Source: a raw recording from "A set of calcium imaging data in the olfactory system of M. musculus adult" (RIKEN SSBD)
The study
The authors use in vivo two-photon GCaMP imaging of sensory neuron cell bodies, their axon terminals in glomeruli, and mitral/tufted (M/T) cells, comparing activity during nasal airflow (natural breathing, artificial sniffing or continuous flow) and during odors at several dilutions.

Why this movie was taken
It is one recording of many in that collection. A tracheotomized living mouse has GCaMP3 (brighter when calcium rises) in M/T cells of the olfactory bulb; that these are dendrites in glomeruli is inferred. Odor: acetophenone 1:100 (from the file label) for 12 s. Onset near 55 s, so an end near 67 s, is inferred, not recorded. Artificial sniffing, one cycle per 0.6 s (about 6 frames), is also inferred. Both panels show the same 282 x 24 µm strip, 0.66 µm per displayed pixel. Top: gray fluorescence, fixed contrast. Bottom: dF/F against the 48-53 s mean, blurred 4 µm: black no change, red +30%, yellow +80%, white +150% or more, blue -25%, cyan -50%. Frames are 0.096 s apart, each the mean of 3 scans, covering 48.0-75.9 s of an 81 s recording. No motion or bleaching correction, so tissue movement can mimic signal.

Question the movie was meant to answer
Does M/T calcium change around the odor period or with the sniff cycle, and if so where in the strip, when and in which direction?

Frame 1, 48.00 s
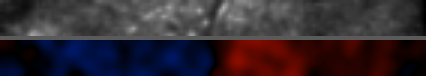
Mitral and tufted (M/T) cells, the output neurons of the olfactory bulb, probably contribute the dendritic tufts seen here. In glomeruli, such tufts receive glutamate from the axons of sensory neurons that share one odorant receptor, while local interneurons and granule cells inhibit M/T cells. Depolarization and spiking let calcium into the dendrites and brighten GCaMP3, which reports that calcium with a lag of tenths of a second. From other work, many sensory neurons also respond to airflow pressure, so sniffing can drive M/T cells without added odor. The tracheotomy separates nasal airflow from breathing, and acetophenone, expected in about 7 s, will test what odor adds to that rhythm.

The network is already active before odor, and unevenly so. The neuropil just beyond a narrow dark cleft sits roughly 10-17% above its own baseline mean, fading to a rise of about 5% farther away, while the punctate neuropil on the other side sits modestly below its mean. The sign flips at the cleft, probably a vessel or a border between glomeruli, which suggests that separate dendritic groups are at different phases of ongoing activity, perhaps of the sniff cycle. One frame cannot show rhythm, and a fall below the mean need not be inhibition. Tissue movement could add to the contrast, though such broad, opposite-signed areas fit it less well.

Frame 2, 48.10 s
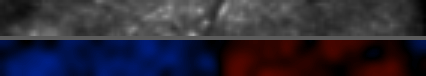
The M/T dendrites beyond the cleft probably hold less calcium than a tenth of a second ago. Their rise above the mean has fallen to roughly half and become patchier, while the neuropil on the other side stays modestly below its mean. There the deficit now reaches the far end, including a bright profile at the strip's edge that was near its mean and has dimmed. With odor still about 7 s away, this could be the falling phase of sniff-driven activity, as calcium is pumped out and unbinds from GCaMP3.

The decline is quick for GCaMP3, which in other preparations takes a few tenths of a second to decay, and one step is not clearly larger than frame-to-frame noise. The cleft has not visibly shifted, so sideways tissue movement is a weak explanation, but a small change in depth could dim both sides. The sign difference across the cleft persists, which modestly supports separate dendritic groups; a rhythm is still unproven.

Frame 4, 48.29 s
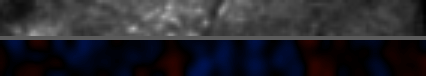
The M/T dendrites on the two sides of the cleft are moving in opposite directions, and both now lie near their means. The punctate neuropil first dips further, then recovers almost completely within about 0.1 s, with scattered spots slightly above the mean. Its bright profiles brighten again, including those near the far end. Beyond the cleft, the earlier rise has gone, leaving weak patches of both signs and a slight deficit next to the cleft.

Calcium is probably entering one dendritic group as the other finishes clearing it. Sensory input arriving at different sniff phases could do this, as could inhibition delaying one group. From the first frame to here is about half the inferred 0.6 s cycle, which fits a rhythm without proving it.

A uniform change in brightness cannot explain the opposite trends, but tissue tilt could, and the fast recovery is suspicious for GCaMP3. Odor is still expected to be well ahead, so it need not be involved.

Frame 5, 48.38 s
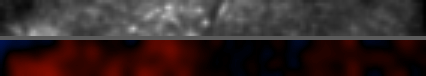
The M/T dendrites in the punctate neuropil are probably still taking in calcium: their recovery has carried past the mean to about 5-7% above it, and to about 15% where it is strongest. The rise is greatest around the bright profiles at the far end and among the brightest puncta, and fades toward the cleft. Beyond the cleft the fall has stopped. The slight deficit there has mostly filled in, and weak positive patches extend farther out, so the two sides no longer move in opposite directions.

The punctate side has gone from below to above its mean since the first frame, about 0.4 s ago, while the neuropil beyond the cleft has lost its early rise and sits at its mean. That fits sensory drive reaching separate dendritic groups at different sniff phases, but a repeat is needed to show rhythm. Movement remains a rival: one bright profile at the strip's edge dims while the neuropil around it brightens, and the far corner dips beside the strongest rise, as a small tissue shift could produce. Acetophenone is not expected for over 6 s, so airflow or spontaneous activity are likelier drivers.

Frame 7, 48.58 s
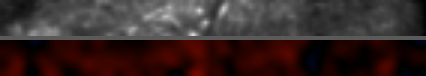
The M/T dendrites beyond the cleft now join the rise: within about 0.1 s their neuropil goes from its mean to about 7% above it, locally near 11%. That gain then holds in the half nearer the cleft but breaks up farther out, where a small patch slips below the mean. On the punctate side, the far end, which rose first, is already losing signal, while dendrites beside the cleft stay raised.

Calcium entry is probably passing its peak in the earlier group as the later one fills, so a lag describes the two sides better than the opposite phases I suggested earlier. Sensory input arriving at slightly different times could produce this. The renewed rise beyond the cleft comes roughly one inferred sniff cycle after the first, though weaker, and the punctate side has not yet had time to repeat its deficit, so rhythm gains modest support. Some bright profiles fade while neighbours brighten, so a small focus shift may contribute.

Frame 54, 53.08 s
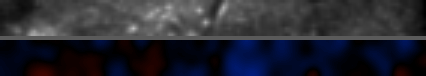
The M/T dendrites are still in their pre-odor state, but their calcium is rhythmic. For about seven cycles the neuropil on both sides of the cleft has risen and fallen every 0.6 s by about 8-10% from trough to peak, with no sustained shift of the mean. This matches the inferred artificial sniff, so airflow alone probably drives these tufts, letting in calcium that is largely cleared before the next sniff.

The lag seen earlier holds on average: the dendrites beyond the cleft follow the far punctate end by somewhat under 0.1 s. Single cycles vary. In the last one both sides peak together, then the neuropil beyond the cleft drops first and is now at its low while the punctate side is patchy around its mean. Farther out, the dim neuropil shows no clear 0.6 s rhythm, only a slow rise to about 9% near 52.2 s.

Such unequal coupling argues against movement of the whole tissue, and sideways shifts stay near 0.1 µm. Small changes in depth remain possible, because the streak beside the cleft sharpens and a bright spot at the strip's edge waxes and wanes. Acetophenone is expected in about 2 s.

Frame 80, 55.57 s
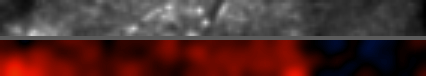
The M/T dendrites on both sides of the cleft probably receive their first odor-driven input. Until now they kept their small sniff-paced pulses, with a sag to about 10% below the mean beyond the cleft near 54.2 s. After a shared dip over about 0.3 s, their neuropil jumps within about 0.1 s to roughly 10-20% above the mean. The rise appears first at the far end of the punctate side, where foci now reach about 30%. It crosses the cleft and stops abruptly about 55 µm beyond it, while the neuropil past that border stays near its mean.

Acetophenone, inferred to start near 55 s, probably activates sensory axons that release glutamate onto these tufts, depolarizing them and letting calcium in. The silent neuropil may belong to glomeruli with less sensitive receptors. Because the stretches on both sides of the cleft start almost together, this first input does not tell whether they are separate glomeruli.

Puncta keep their places as the diffuse neuropil brightens, so movement fits poorly, although the streak beside the cleft fluctuated beforehand. This is larger than the preceding fluctuations, but a strong sniff-driven or spontaneous burst remains possible until the rise persists or repeats.

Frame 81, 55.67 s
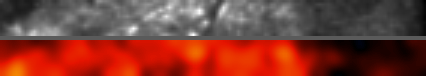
The responding M/T dendrites are still taking in calcium fast. Within about 0.1 s their neuropil has roughly doubled its rise, to about 30-40% above baseline, with foci near 50% or more at the far end of the punctate side, beside the cleft and just inside the silent border. This exceeds the earlier fluctuations and strengthens the case for odor drive, though a single strong sniff-driven burst is not excluded.

Sensory glutamate is probably depolarizing many tufts together. In other work, external tufted cells and coupling among M/T dendrites amplify such input within a glomerulus. The active stretch spans about 200 µm, wider than a typical mouse glomerulus, so it probably includes several glomeruli.

The border holds: beyond it, the dendrites only recover from a slight dip to near or just above their mean, perhaps through weak input or out-of-focus light. Puncta brighten in place along with the diffuse neuropil, which movement would not readily produce.

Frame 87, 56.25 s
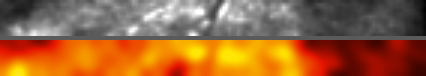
The responding M/T dendrites take in a second, larger pulse of calcium about one inferred sniff cycle after the first, making odor drive paced by sniffing the likeliest explanation. The first pulse peaks within 0.1-0.2 s. The punctate neuropil then falls to about 20-25% by 56.05 s, before climbing within 0.2 s to about 45-55%, with foci near 80%. Each sniff probably brings fresh acetophenone and a new glutamate volley before calcium clears and GCaMP3 decays, so the pulses add up.

The cleft now separates two behaviours: between it and the border, the dendrites hold about 43-50% through the trough, then reach about 66%, with foci near 80%. Longer-lasting sensory input or weaker inhibition could sustain them, so at least two responding groups are likely.

Beyond the border, the neuropil is not silent, as I had called it, but rises to about 10-20%. It dips at 56.15 s as its neighbours climb, so scattered light alone fits poorly; weak input is possible. Puncta stay in place, arguing against movement.

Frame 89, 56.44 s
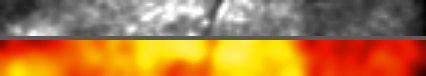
The strongest-responding M/T dendrites complete the upstroke of their second calcium pulse within about 0.1 s, averaging roughly 75-85% above baseline with foci just over 100%, then hold there. Calcium entry and clearance are probably near balance, with GCaMP3's lag helping to flatten the peak. This zone extends about 50 µm to either side of the cleft, so at the crest the two sides nearly match, although the far side is a little stronger. Their different depths of trough before this crest still suggest separate groups. Farther into the punctate neuropil the rise stays near 45-60%, and the far-end focus peaks and begins to fade, perhaps reflecting weaker or briefer sensory input.

Beyond the border, the dim neuropil keeps climbing, from about 17% to 32%, as its neighbours level off. That later time course favours weak, delayed input of its own over scattered light. Detector background makes up more of the signal in so dim a region, so its percentage rise is more likely understated than inflated by background. Bright profiles hold their positions, so movement explains little.

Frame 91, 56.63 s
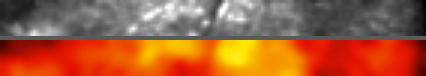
The responding M/T dendrites are now clearing calcium from their second pulse faster than it enters, probably because the sniff's glutamate volley has ended and local inhibition is curbing their firing. The far punctate end, already fading, drops from about 48% to 29% within 0.2 s, and its focus falls by nearly half. Dendrites beside the cleft on the punctate side fall from about 75% to 52%. The core just beyond the cleft holds longest: it keeps about 79% for another 0.1 s before falling to about 70%, with foci still near 84%, although neuropil nearer the border is down to about 60%.

This slower clearing resembles the previous trough and strengthens the case for a real difference across the cleft; longer input or weaker inhibition there could explain it. Beyond the border, the dim neuropil barely declines from just over 30%, which further weakens scattered light as its source.

Bright profiles stay in place. The fall is fast but possible for this indicator: in mouse cortical slices GCaMP3 signals halve in about 0.2 s [PMC3465963]. With odor inferred to continue, this is probably a gap between sniffs.

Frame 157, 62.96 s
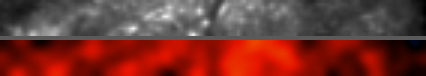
The M/T dendrites now respond more weakly and selectively, although acetophenone is inferred to be still flowing. The two groups did not peak together: the punctate neuropil was strongest on the second odor pulse and then declined, while the group between the cleft and the border kept building to its fourth pulse, averaging about 100% at 57.59 s, before it too declined. In the latest cycle that group falls from about 50% to 23%, and the next pulse reaches only about 31%. The punctate neuropil drops to about 5% at its trough and recovers to about 15-20%. Beyond the border, the dim neuropil runs at roughly 10-20%.

Sensory neuron adaptation, presynaptic inhibition of their axon terminals and local inhibition of M/T cells could all contribute; a falling odor supply is also possible. Bleaching alone fits poorly with such unequal losses.

The sustained group spans about 55 µm and starts sharply at the cleft, so the cleft probably is a glomerular border; mouse glomeruli have a median effective diameter near 78 µm [PMC12686850]. The far punctate end recovers early and the neuropil beyond the border has yet to follow, repeating the earlier order and supporting sniff-timed input to separate groups.

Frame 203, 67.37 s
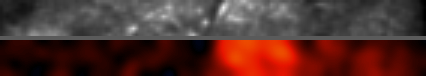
The M/T dendrites have settled, after a brief lapse, into a repeating response. All groups sank together just after the last note, the one between the cleft and the border to about 9% at 63.24 s. Its sniff pulses then recovered to peaks of mostly 40-47%, above the 31% pulse just before, so the response did not simply keep declining. A weaker sniff or less odor in one cycle could explain a dip shared by every group. Since then sensory adaptation and local inhibition have probably been near balance with each sniff's input. In the newest pulse this group rises from about 21% to 46%, with foci near 58%, within 0.3 s, then starts to clear.

The punctate neuropil peaks about 0.1 s earlier, at about 17% at its far end and 11% near the cleft, and is already back near baseline. Those swings are only slightly larger than before odor, so airflow alone could now drive much of them; bright profiles that sharpen and fade suggest some movement too. The dim neuropil beyond the border stays weak, at 10-18%, with its clearest patch as late as 67.27 s, keeping the earlier order.

Odor is inferred to end near 67 s, but this pulse peaks afterward. Residual odor or an inexact end time could explain that, so no offset response is visible yet.

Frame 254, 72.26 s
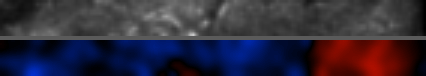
The M/T dendrites end their odor response and two groups trade places. Between the cleft and the border, the pulses shrink from 27% at 67.75 s to 12% at 68.33 s and reach baseline by about 69.2 s, as expected when odor-driven glutamate release stops slightly after the inferred 67 s. Beyond the border, the dim dendrites instead step up from about 13% to 25% within 0.4 s around 67.7 s, during the first of these weakened pulses, and stay near 17-28% to 69.5 s before sagging to about 10-20%.

The formerly strongest group now sits about 5% below its mean, yet each sniff still lifts it by roughly 6-9%, so airflow input persists. Lingering inhibition, sensory adaptation, bleaching or focus drift could cause the small deficit; curved processes coming into view on the punctate side show that focus has shifted there.

The rise beyond the border is harder to dismiss. It fills a sharply bounded stretch of glomerular size, its own fine texture changes little as it appears, and scattered light cannot come from fading neighbours. Three other recordings of this field show the same rise as odor ends. It is probably a true offset response, perhaps release from lateral inhibition or a change in sensory input.

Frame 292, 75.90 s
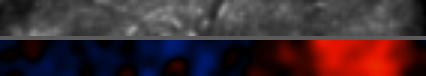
The M/T dendrites between the cleft and the border are back to sniff-paced calcium pulses of pre-odor size, about 9 s after the inferred odor end. Their pulses never stopped, but since about 73 s they have lifted from a lowered baseline to one near or just above the mean, with crests of about 12% at 73.2 s and again at 75.6 s. In the last cycle they climb from about 5% below the mean to 12% above it within 0.3 s, then clear. Sensory neurons have probably recovered from adaptation, or inhibition has lifted. This recovery argues against bleaching as the main cause of their earlier deficit.

The far punctate end peaks about 0.1 s sooner, averaging about 9% with foci near 19%, repeating the odor-period order, while neuropil nearer the cleft mostly stays slightly low.

Beyond the border, the dendrites go through a second, larger rise, to about 36% at 75.04 s, and have since eased to 21-30%. They vary over seconds and follow the sniff only weakly, so a slow state change or lasting release from inhibition fits better than input from each sniff. Drift remains possible for part of this, because bright punctate profiles keep sharpening and fading, but it would have to act mainly within one glomerulus-sized stretch.

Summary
M/T dendrites take up glutamate signals from sensory axons in glomeruli; calcium enters with excitation, then clears, while local inhibition probably limits the response. From 48 s until about 55.5 s, their calcium pulses every 0.6 s by about 8-10% on both sides of the cleft, so airflow alone probably drives them weakly. At 55.57-55.67 s, probably as acetophenone arrives, dendrites on both sides brighten together, up to a sharp border about 55 µm beyond the cleft. Successive pulses build: the punctate neuropil peaks on the second (about 75% near the cleft at 56.44 s), while the group between cleft and border peaks on the fourth (about 100% at 57.59 s). The response then declines until about 62-63 s, dips briefly in all groups at 63.24 s and recovers to repeating pulses of mostly 40-47% between cleft and border. The punctate neuropil loses most of its response. As the strong pulses shrink at 67.7-68.7 s, dendrites beyond the border step up from about 13% to 25%. The group between cleft and border settles slightly below its mean around 70-72 s but keeps small sniff-paced pulses, and later recovers. The dendrites beyond the border rise again, to about 36% at 75.04 s.

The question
Yes: M/T calcium changes both with odor and with the sniff cycle. The odor rise begins at 55.57 s, is strong by 55.67 s, and is largest and longest between cleft and border. There it lasts about 12.5 s, close to the stated odor duration, so odor probably ended slightly after the inferred 67 s. Pulses 0.6 s apart run before, during and after odor in the punctate neuropil and the group between cleft and border, and roughly double in size between cleft and border late in the odor. Sideways movement is only about 0.1 µm and the dim neuropil lacks a clear rhythm before odor, so whole-tissue movement fits poorly; no sniff trace confirms the link. Three other recordings of this field repeat the main pattern, with odor responses starting at 55.3-55.9 s. Decreases are small (about 5-10%) and could include focus drift. The rise beyond the border is a change in the opposite direction to its neighbours, and it too recurs in all four recordings.

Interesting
1. The group between cleft and border sustains its response while the punctate neuropil falls almost to baseline between pulses. Its width, about 55 µm, suits one glomerulus (median effective diameter about 78 µm [PMC12686850]). Receptor sensitivity, adaptation or inhibition may differ. I am confident of the difference, not its cause. Imaging sensory axon terminals in the same glomeruli across dilutions would test input against local processing.

2. The group between cleft and border follows the far punctate end by about 0.06-0.09 s before, during and after odor, and the other three recordings show the same order. Glomerulus-specific sniff timing is likely; glutamate input to M/T dendrites is known to differ in latency between glomeruli [PMC8059884]. Confidence in the lag is fairly high, in its cause moderate. Faster scanning with a recorded sniff signal, at varied sniff rates, would test it.

3. Dendrites beyond the border brighten as odor ends and again several seconds later. Recurrence at the same moment in four recordings, and a sharply bounded area, make focus drift an unlikely main cause, though a reproducible tissue shift is not excluded. Release from lateral inhibition is one explanation. Changed sensory input is another, because in other work M/T suppression was nearly always matched by reduced glutamate input [PMC8059884]. Blank trials with a calcium-insensitive marker, glutamate imaging and GABA receptor block would separate these.

